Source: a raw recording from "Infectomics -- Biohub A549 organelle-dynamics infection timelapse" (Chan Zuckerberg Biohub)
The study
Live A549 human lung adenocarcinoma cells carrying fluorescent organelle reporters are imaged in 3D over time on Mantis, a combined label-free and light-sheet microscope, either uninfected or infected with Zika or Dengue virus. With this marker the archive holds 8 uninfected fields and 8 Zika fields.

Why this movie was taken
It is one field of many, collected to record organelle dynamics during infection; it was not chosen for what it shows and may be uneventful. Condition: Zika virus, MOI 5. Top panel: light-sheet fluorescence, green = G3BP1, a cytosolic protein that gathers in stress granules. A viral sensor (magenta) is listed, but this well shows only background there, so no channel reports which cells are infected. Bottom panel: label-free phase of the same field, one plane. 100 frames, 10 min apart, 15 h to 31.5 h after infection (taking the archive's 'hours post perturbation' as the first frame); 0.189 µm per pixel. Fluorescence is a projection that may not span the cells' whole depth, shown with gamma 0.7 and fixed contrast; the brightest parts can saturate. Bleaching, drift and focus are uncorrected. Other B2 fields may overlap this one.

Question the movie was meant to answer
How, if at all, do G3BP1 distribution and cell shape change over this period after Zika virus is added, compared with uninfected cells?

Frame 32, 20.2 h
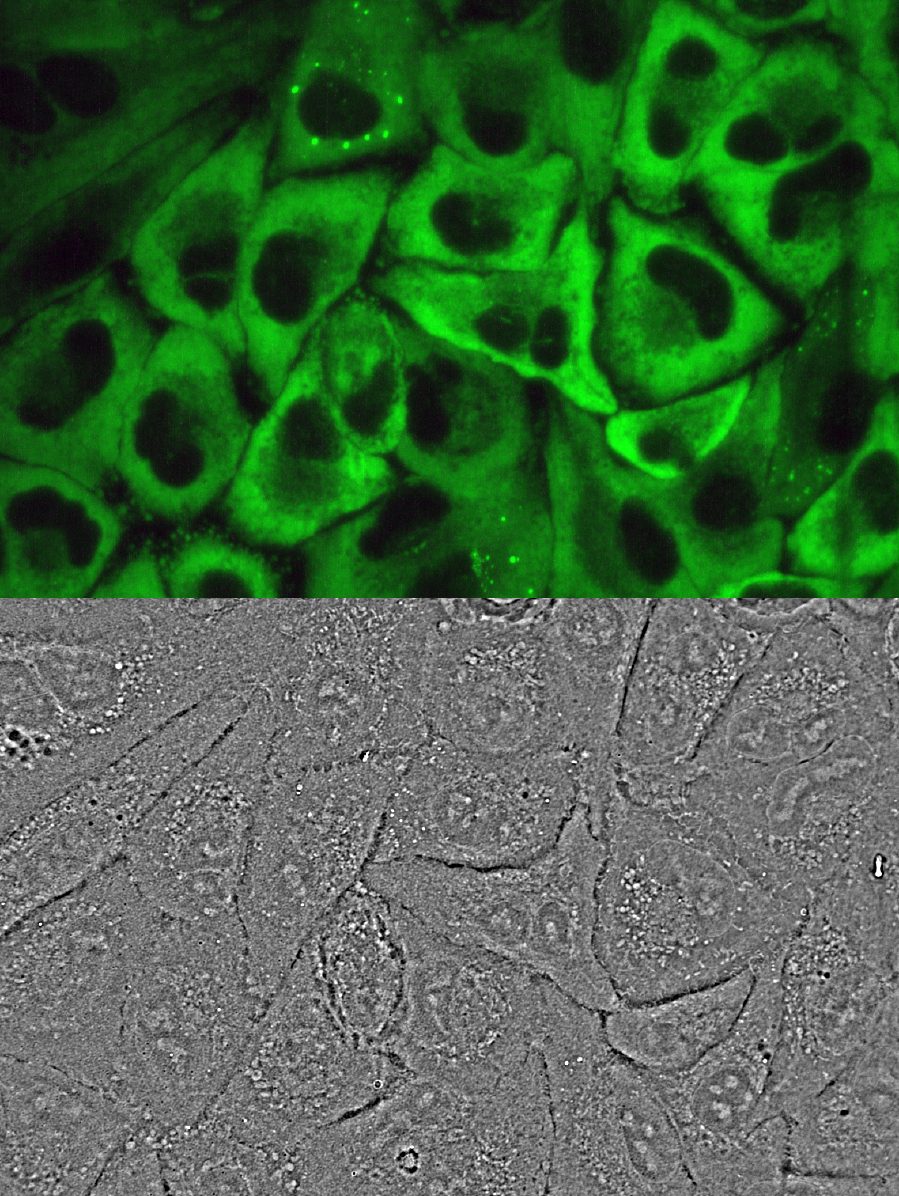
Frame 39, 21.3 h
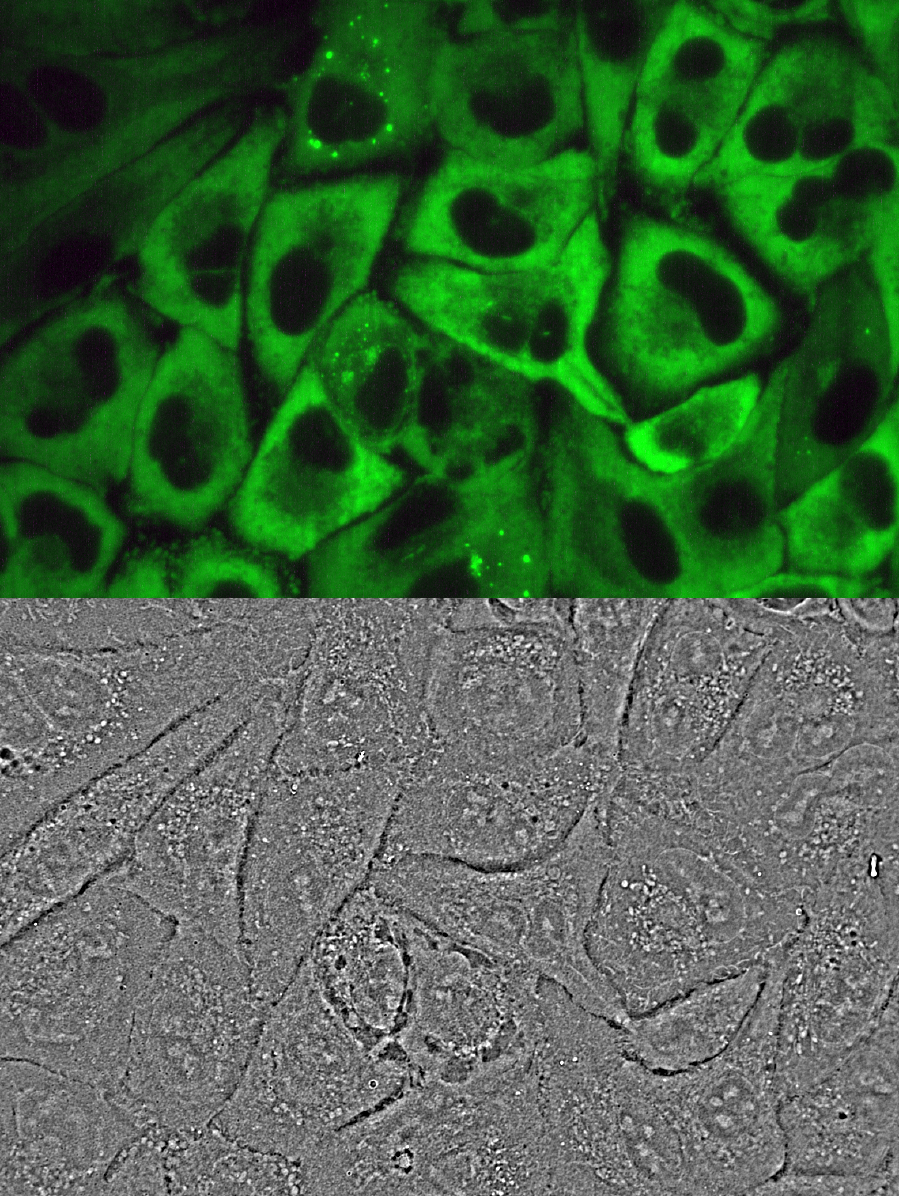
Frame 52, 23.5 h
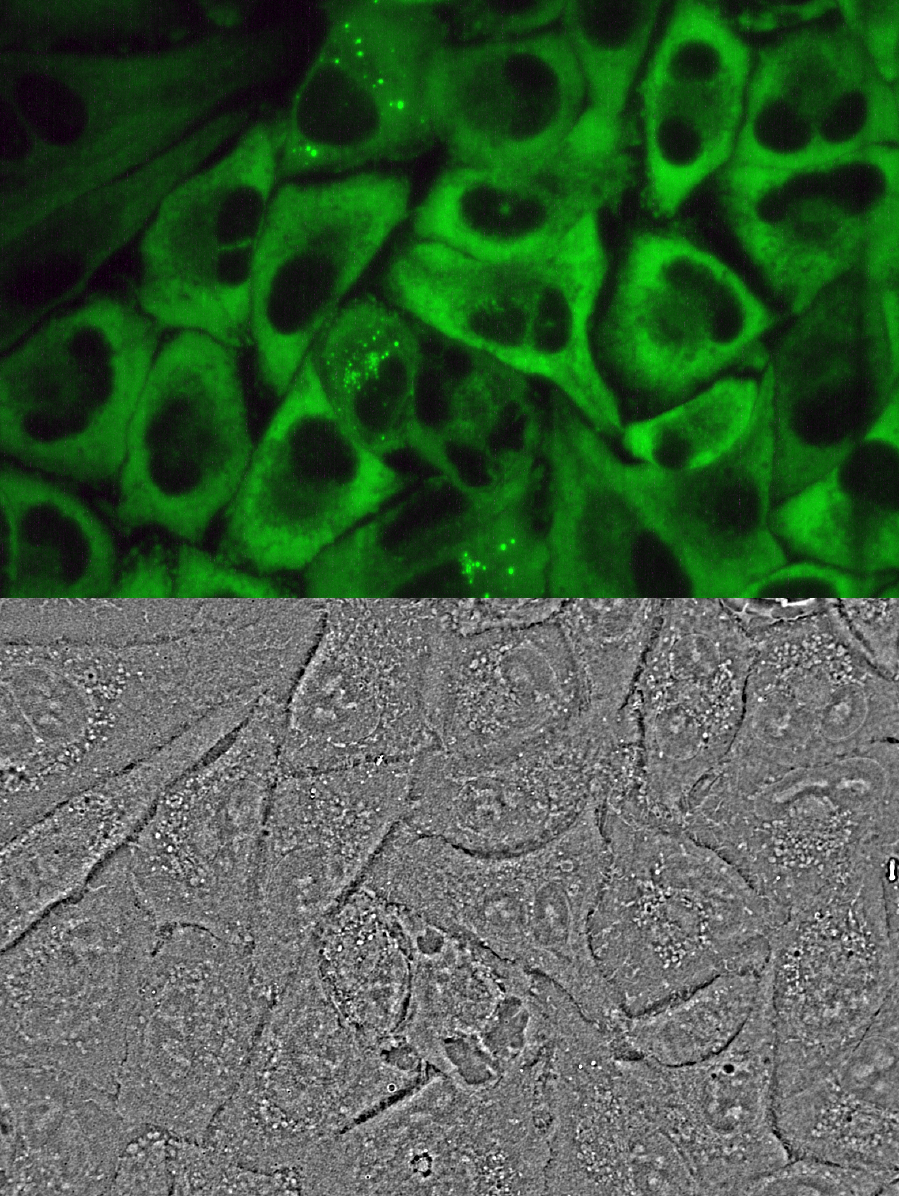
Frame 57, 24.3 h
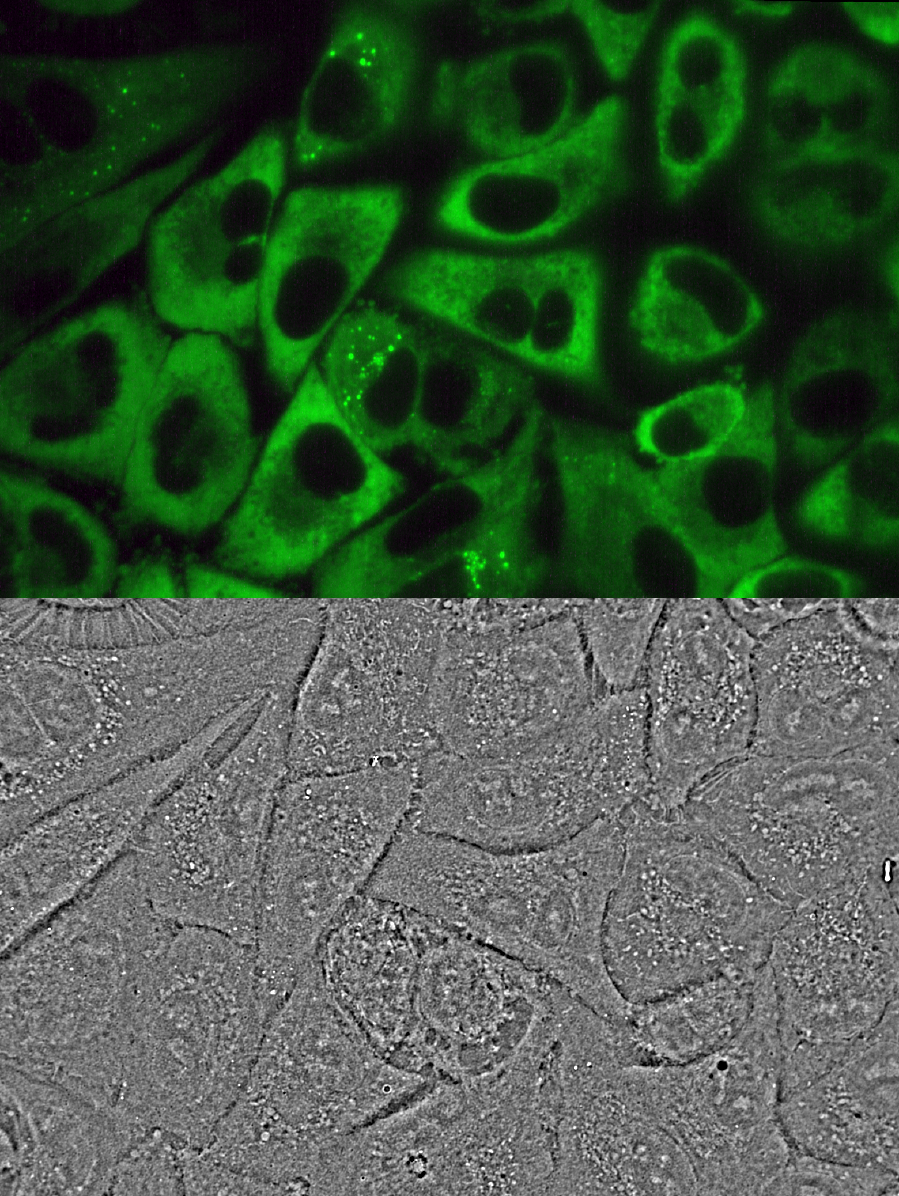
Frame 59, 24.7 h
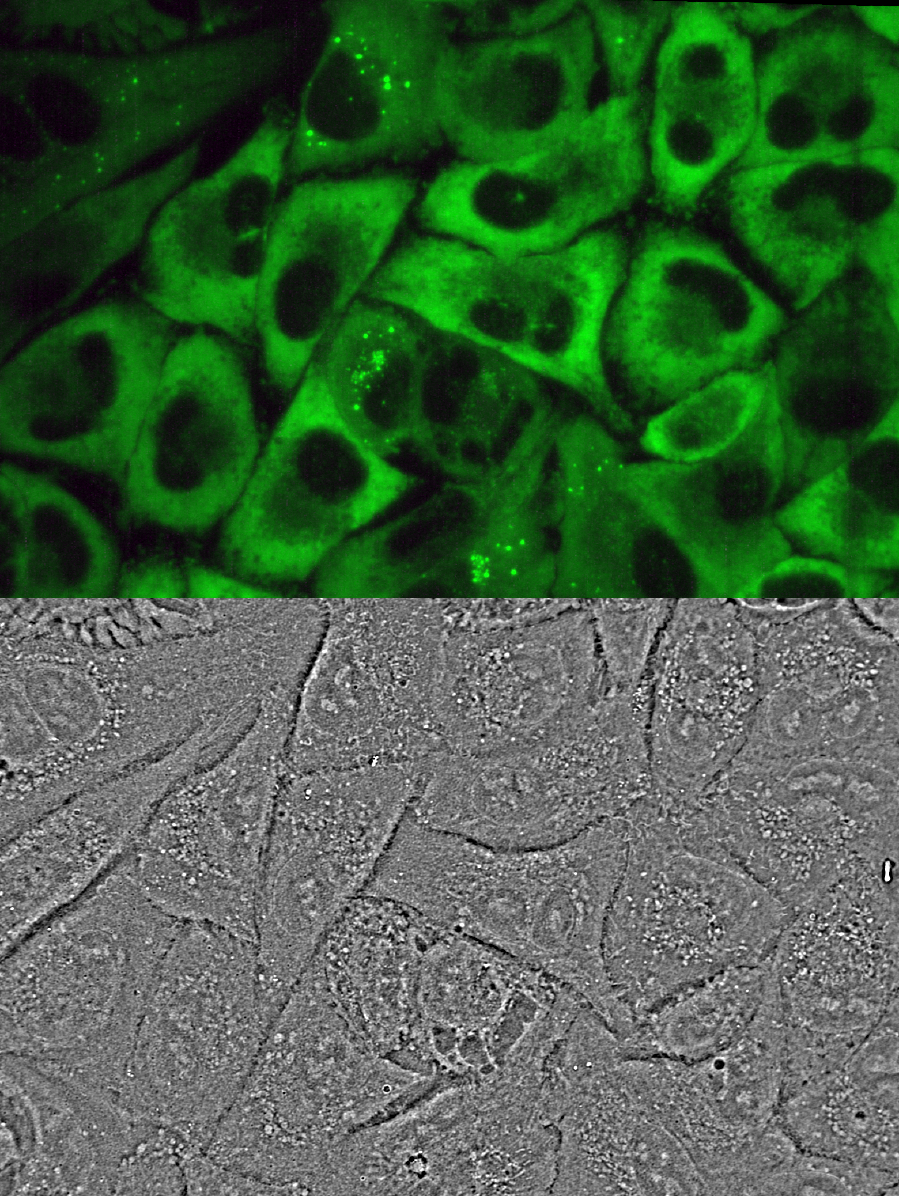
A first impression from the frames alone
Vacuolation and G3BP1 condensation occur in opposite orders in different cells. The oval cell shows a chain of marginal dark bodies in phase by 20.2 h, then puncta by 21.0 h. Its neighbour vacuolates from about 21.0 h, gains fine puncta at 23.8 h and a juxtanuclear patch from 24.8 h. The right-hand dim cell reverses this: puncta at 20.2 h, a patch at 21.5 h, vacuoles only from about 26.2 h. The oval cell's marginal bodies also become inconspicuous after about 22 h while its puncta cluster brightens. A simple chain in which one change causes the other does not fit. Two parallel responses, one membrane or ion-linked and one translational, would fit; that is inference.

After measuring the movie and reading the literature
Vacuoles and G3BP1 granules arise in either order
In six closely timed cells from one Zika-exposed well, clear vacuoles came before bright G3BP1 granules in four and after them in two, and one of those two later made a second set of granules.

Tests that are missing come first. No marker shows which B2 cells are infected, what the vacuoles are, or whether translation has stopped; order was not scored blind in every cell. What follows is about timing in a few clear cells.

G3BP1 can condense into granules, and cells can fill with clear vacuoles. Six cells in three fields of well B2 were timed closely: four showed vacuoles first, two showed granules first. Both orders within one field were clear only in the main movie, 1 of 5 Zika fields.

In the main movie the oval cell shows marginal dark bodies at frames 31-32 and puncta at 36. Dark area falls from 65 to 13-22 µm2 while spot contrast triples, although thin rims persist. Its neighbour vacuolates at 37-38 and gains puncta at about 55. The right dim cell has granules at 32, a soft patch until about 50, and vacuoles by eye at 66-68, measured slightly later. Late spots in that cell are probably ragged edges, but a second granule wave there is not excluded.

Two B2_000001 cells are vacuole-first, with lags of about 20 and 4 frames. C2_001001 has about three vacuole-first cells on coarse sampling. The B2_001001 cell is puncta-first. Three cells show puncta without evident vacuoles and two the converse. One uninfected field showed neither.

The B2_001001 cell changes the reading. Its early granules clear, a smooth juxtanuclear body forms, vacuoles open at 67-68, and finer puncta appear at 81. The vacuoles then shrink only partly, with dark area rising again by frame 98. This is one cell.

Projection and focus could shift onsets: sharpness drifts and steps at frame 36, near the oval cell's onset, and peaks at 57, near the neighbour's. They are unlikely to produce both orders, because lags reach 18-35 frames, the right cell's granules appear without a sharpness jump, and vacuoles show in both channels.

A single fixed order is contradicted within the imaged depth. Two separable responses is the best account; a common late sequence with an optional early episode remains open, since 6 of 9 closely followed vacuolated cells gained puncta afterwards and 3 did not. The membrane or translation mechanism is untested. Late puncta could be RNase L-dependent bodies.

The nearest opened paper reports stress granules in 10% of Zika-infected A549 cells; Zika-induced vacuoles are known too (abstract). Their order in single living cells was not found in the searches made.

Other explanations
1) A common late sequence (vacuoles, then fine puncta) with an optional early granule episode. For: of 9 vacuolated cells on close strips, 6 gained puncta afterwards (4 vacuole-first, the two-wave cell, and less certainly C2_001000's centre cell). Against: 3 of 9 did not (the main right cell, which died, and two C2_001000 cells followed to frame 90); lags of 4-20 frames. About 25%; the data do not separate it well from the best account.
2) Early granules are stress granules and late fine puncta are RNase L-dependent bodies. For: A549 cells make both, and the latter are smaller, rounder (PMC10830107). Against: no second marker; that paper says the two are generally mutually exclusive. About 25%; concerns identity, so compatible with either order account.
3) Depth or focus hides one feature early. For: one phase plane, partial-depth projection, sharpness drifts and steps at frame 36 and 57; texture also changes at frame 80-81 of B2_001001, where sharpness was not measured. Against: right-cell granules appear without a sharpness jump, lags reach 18-35 frames, puncta persist many frames after onset, and vacuoles show in both channels. About 10% for the existence of both orders; greater for any exact onset.
4) Phototoxicity or reporter level. For: only one uninfected field opened. Against: its spot count stays 26-57, and by eye has no granules or vacuolated cells. About 5%.
5) A universal chain in which one always precedes the other: contradicted within the imaged depth by the 4-to-2 split.

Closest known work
Nearest opened: PMC10830107 (passages). 10% of Zika-infected A549 cells hold stress granules at 24 h, nearly all granule-positive infected cells positive for phosphorylated eIF2alpha; RNase L-dependent bodies are described as different G3BP1-positive bodies. Same virus, cell type and protein. Differs: no vacuoles or single-cell order in the passages read. Left as new: order of granules and vacuoles in the same living cells, including a two-wave cell (1 cell).
PMC6613768 (opened, passages): 1-25% of untreated Zika-infected cells hold granules, depending on marker. Same: granules in a minority. Differs: immunofluorescence, Huh7 in the passages read, no vacuole timing.
PMC9555206 (abstract only): Zika induces intracellular vacuoles, called a signature of paraptosis, in neural progenitors. Same: vacuolation. Differs: G3BP1 not mentioned.
PMC7508361 (abstract only): caspase-independent effect in infected myoblasts. Context only.
PMC6971992 (abstract only): review of Zika and the ER.
PMC8857493 (abstract only): flavivirus recruits VCP-NPL4 to disassemble stress granules; no vacuole timing in the abstract.

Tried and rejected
First count (threshold 0.3 of cell median, shallow phase threshold) gave 10-30 'puncta' in plain cells and no rise in dark area at visible vacuolation, so it was discarded. The stricter version finds the visible cases, except puncta in the neighbour and late spots in the right cell. Field-wide counts are weak evidence: the main movie starts at 127 spots, falls to 34 and peaks at 156, so it is not a simple rise; the other two B2 fields start at 57 and 56 and peak at 226 and 128. Field-wide dark area also rises in the uninfected field (72 to 390 µm2, from dead or rounded cells), so it is not used as a vacuole measure. The B2_001001 cell's dark area falls from 124 (frame 77) to 62 (frame 92) but is 108 again at 98, so 'vacuoles shrink' is only partly supported. Edge-matching between B2 fields peaked at 0.32-0.68 against 0.93 for a true match: no overlap found, not proof. Only clear cells were followed, so frequencies and randomness were not tested.

